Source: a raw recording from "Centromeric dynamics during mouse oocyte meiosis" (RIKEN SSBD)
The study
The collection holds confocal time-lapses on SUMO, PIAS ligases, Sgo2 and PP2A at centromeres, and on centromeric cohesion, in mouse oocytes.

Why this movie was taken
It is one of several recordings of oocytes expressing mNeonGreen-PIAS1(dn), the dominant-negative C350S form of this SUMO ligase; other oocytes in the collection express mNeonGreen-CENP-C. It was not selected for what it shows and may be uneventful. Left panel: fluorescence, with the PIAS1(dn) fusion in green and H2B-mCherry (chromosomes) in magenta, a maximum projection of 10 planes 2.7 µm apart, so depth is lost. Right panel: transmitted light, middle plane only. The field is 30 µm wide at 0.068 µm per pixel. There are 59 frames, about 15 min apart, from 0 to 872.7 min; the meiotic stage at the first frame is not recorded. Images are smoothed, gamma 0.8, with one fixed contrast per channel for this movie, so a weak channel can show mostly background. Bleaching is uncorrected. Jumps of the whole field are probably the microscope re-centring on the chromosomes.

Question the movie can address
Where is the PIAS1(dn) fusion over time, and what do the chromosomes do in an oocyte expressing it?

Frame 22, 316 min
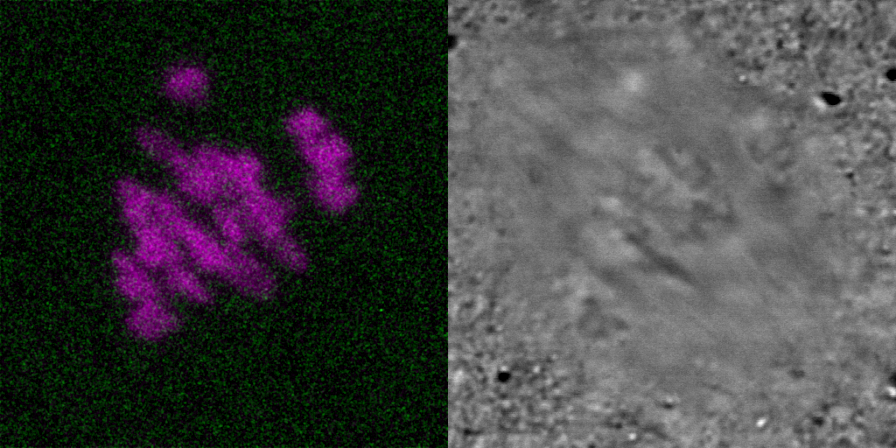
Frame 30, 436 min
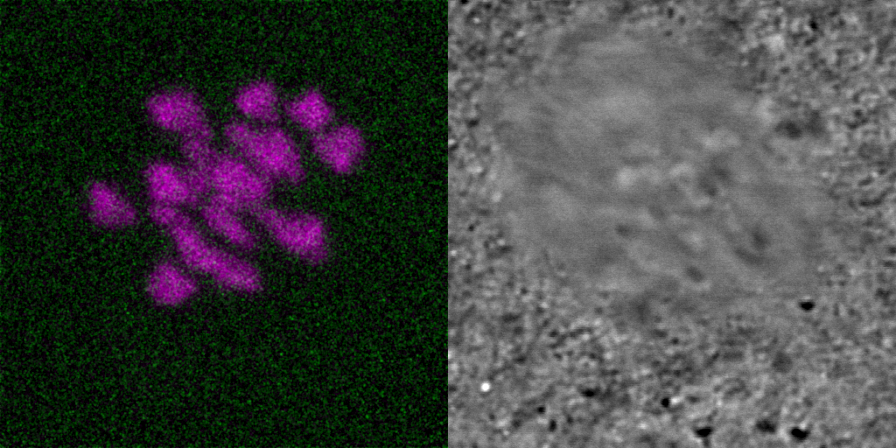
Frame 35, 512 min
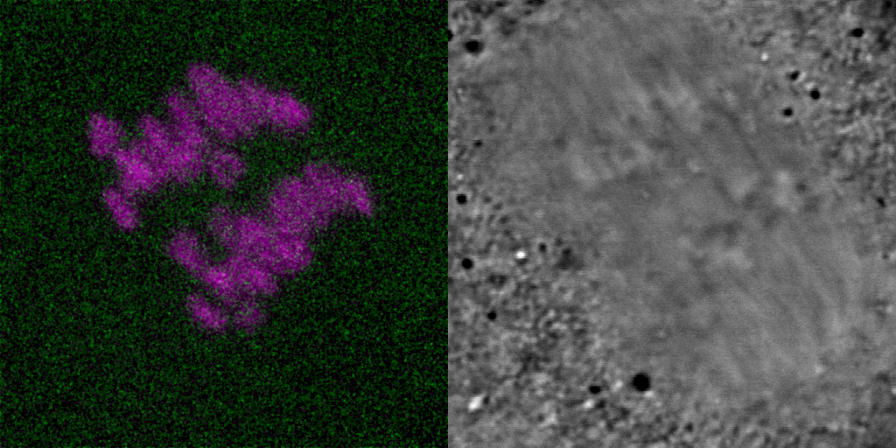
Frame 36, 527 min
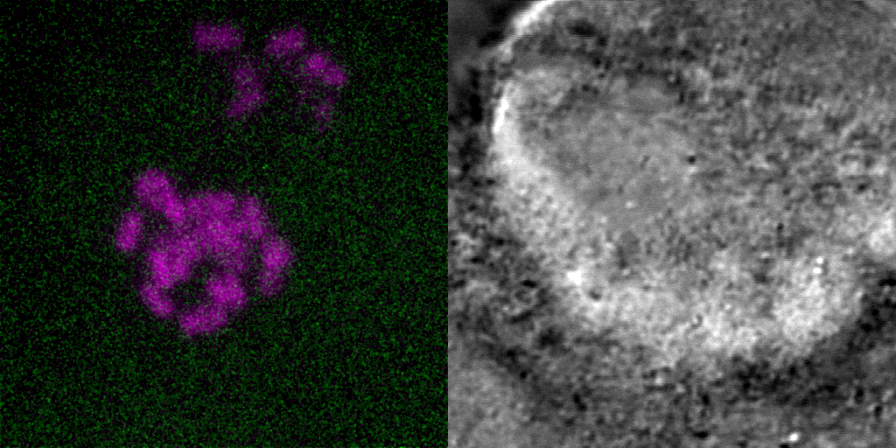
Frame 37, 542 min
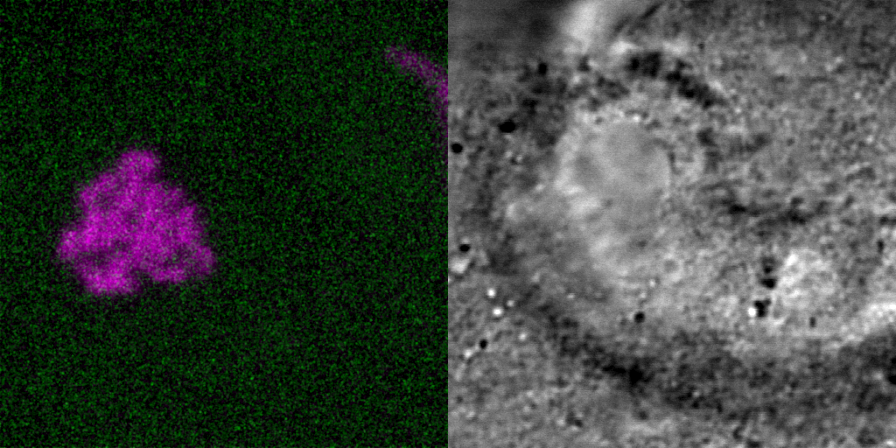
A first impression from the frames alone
Metaphase I alignment is reached, lost for over two hours while the spindle zone rounds up, then regained just before anaphase. Seen: bivalents form a tight band at 286 min and loosen by 316 min. They stay spread until about 436 min, with rounded bodies around elongated parallel central ones, then tighten again by 466-497 min and separate by 512 min. The clear zone changes in parallel: long and streaked, then smaller and rounder with faded streaks at 391-421 min, then long and streaked again. Known: repeated error correction or loss of spindle bipolarity can undo alignment, and a tilted plate would project as a broad group. Inference: either the spindle shortened or partly collapsed and recovered, or it tilted toward the viewing axis and back. Simple tilt does not easily explain round and elongated bivalents coexisting side by side. If the instability is real, SUMO-dependent control of kinetochores or the spindle is a candidate, but this oocyte has no control.

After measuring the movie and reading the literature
Loosened metaphase plate may be a tilted spindle
In one mouse egg cell the chromosomes seem to line up, scatter for over two hours and line up again; flat-image measurements fit a lined-up plate that tipped about 45 degrees and tipped back, but no depth data were available to prove it.

First, what could not be done: there is no z-stack or spindle label, so whether this spindle tilted was never measured in three dimensions. The maximum projection itself could produce the whole appearance.

What is seen, in one oocyte: meiosis I chromosomes form a narrow band at 286 min, spread by 316 min, stay spread to about 450 min, narrow again at 482-497 min and separate at 512 min. Spread along the short axis goes 1.99 -> 3.0-3.5 -> 1.66 µm while the long axis stays at 4.2-4.8 µm. The granule-free spindle zone shortens from more than 30 µm to about 25 µm and returns to at least 34 µm.

A real loss of alignment and a turning spindle look alike here. Two size estimates favour turning: a plate of the edge-on size tilted 40-45° would show the observed spread, and a spindle of the observed width, cut at 45°, would look about 25 µm long. The zone regains length at an unchanged width of about 19 µm, and the bivalents keep their arrangement between frames better than rotated controls, although a static spread would do that too.

Evidence against, or that failed: zone width falls from 23.2 to about 20 µm as the spread begins, which tilt alone does not predict. Bivalents are brighter towards one pole in transmitted light, in 12 of 12 frames from 301 to 467 min, which looked like a focus difference. But the tight CENP-C control plate has a stronger gradient in nearly the same direction, so this is not evidence specific to tilt. In that control the zone also shortens, to 27 µm near the cortex, without comparable plate widening, so zone length is not specific either. I lowered the probability of tilt to about 70%; 15% goes to tilt with some real loosening and 13% to real loss.

Of 5 other movies, one PIAS1(dn) oocyte (L31) shows a weaker tight-then-looser sequence; L35 and L11 do not, the usable CENP-C control does not in its available frames, and L7 cannot be tested. Two of 4 PIAS1(dn) oocytes against 0 of 1 control supports no link to the ligase. What would cause a tilt is also untested.

The record has no paper text and the source paper was not found. The nearest work opened measures mouse meiosis I alignment along a 3D axis; spindle rotation is described for anaphase II, and SUMO-dependent alignment defects in worm and mouse oocytes. Nothing new is established. I score it as a probable viewing-geometry effect that the original stacks could settle.

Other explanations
(a) Tilt plus real loosening of some bivalents: about 15%. For: isolated outer bodies at frames 21-30; frame 20 looser than frame 34. Against: tilt alone accounts for the measured spread. Needs z. (b) Real loss of alignment in a shortened, recovering spindle: about 13%. For: zone and plate change together, and zone width also falls during frames 20-24. Against: the long axis of the plate is unchanged, width stays at about 19 µm while the zone re-lengthens, and the constellation is steady rather than scrambled. Needs z and tubulin. (c) Display, bleaching, drift or re-centring: under 2%; thresholds are stable and shapes change gradually. (d) A PIAS1(dn)-specific effect: not testable with 1 usable control. On round beside elongated bodies, the reader's reason against tilt: isolated bodies at frame 28 measure 4.0 x 1.6 and 2.9 x 2.7 µm. A 45° tilt shortens axial length only to 0.7, so the long one would be about 5.5 µm, inside the 6-7 µm edge-on plate width. Both shapes are also seen together in CENP-C L21, frames 17 and 23. The argument does not exclude tilt.

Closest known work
Nearest opened: PMC12214816 (passages): mouse oocyte MI, H2B-mCherry with EGFP-MAP4, alignment measured along the spindle axis in 3D. Same stage and chromosome marker; differs in perturbation (MPS1 inhibition) and in having the 3D axis this question needs. PMC8448345 (passages): 3D tracking of spindle rotation in mouse oocytes; anaphase II, not a metaphase I tilt. PMC5222697 (passages): loss of the PIAS orthologue GEI-17 causes congression failure; C. elegans, not a reversible loss. PMC11496499 (passages): Aurora-B SUMO-site mutants misalign chromosomes in mouse MI oocytes; different perturbation, and in the passages read no time course of reversible loss. PMC6680117 (abstract only): 3D chromosome dynamics in mouse meiosis II. Left as new: nothing established; only one possible, untested reversible loss.

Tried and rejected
Transmitted-light gradient as a depth cue: looked strong within this movie (pooled frames 22-31, 0 of 2,000 permutations as extreme, though frames are not independent; frames 16-20 p 0.23; frames 33-34 reversed, p 0.09), but failed as a specific test because the tight CENP-C plate in L21 shows it too. Its absence in zone pixels outside chromosomes does not rescue specificity. Linking with rigid/affine fits: residuals 0.6-1.0 µm, no null, replaced by a check. Fluorescence brightness as a depth cue: no consistent trend. Projected bivalent length: no clear change (median 2.5-3.1 µm), uninformative because bivalents merge in tight frames; no isolated elongated bodies exist there to compare.

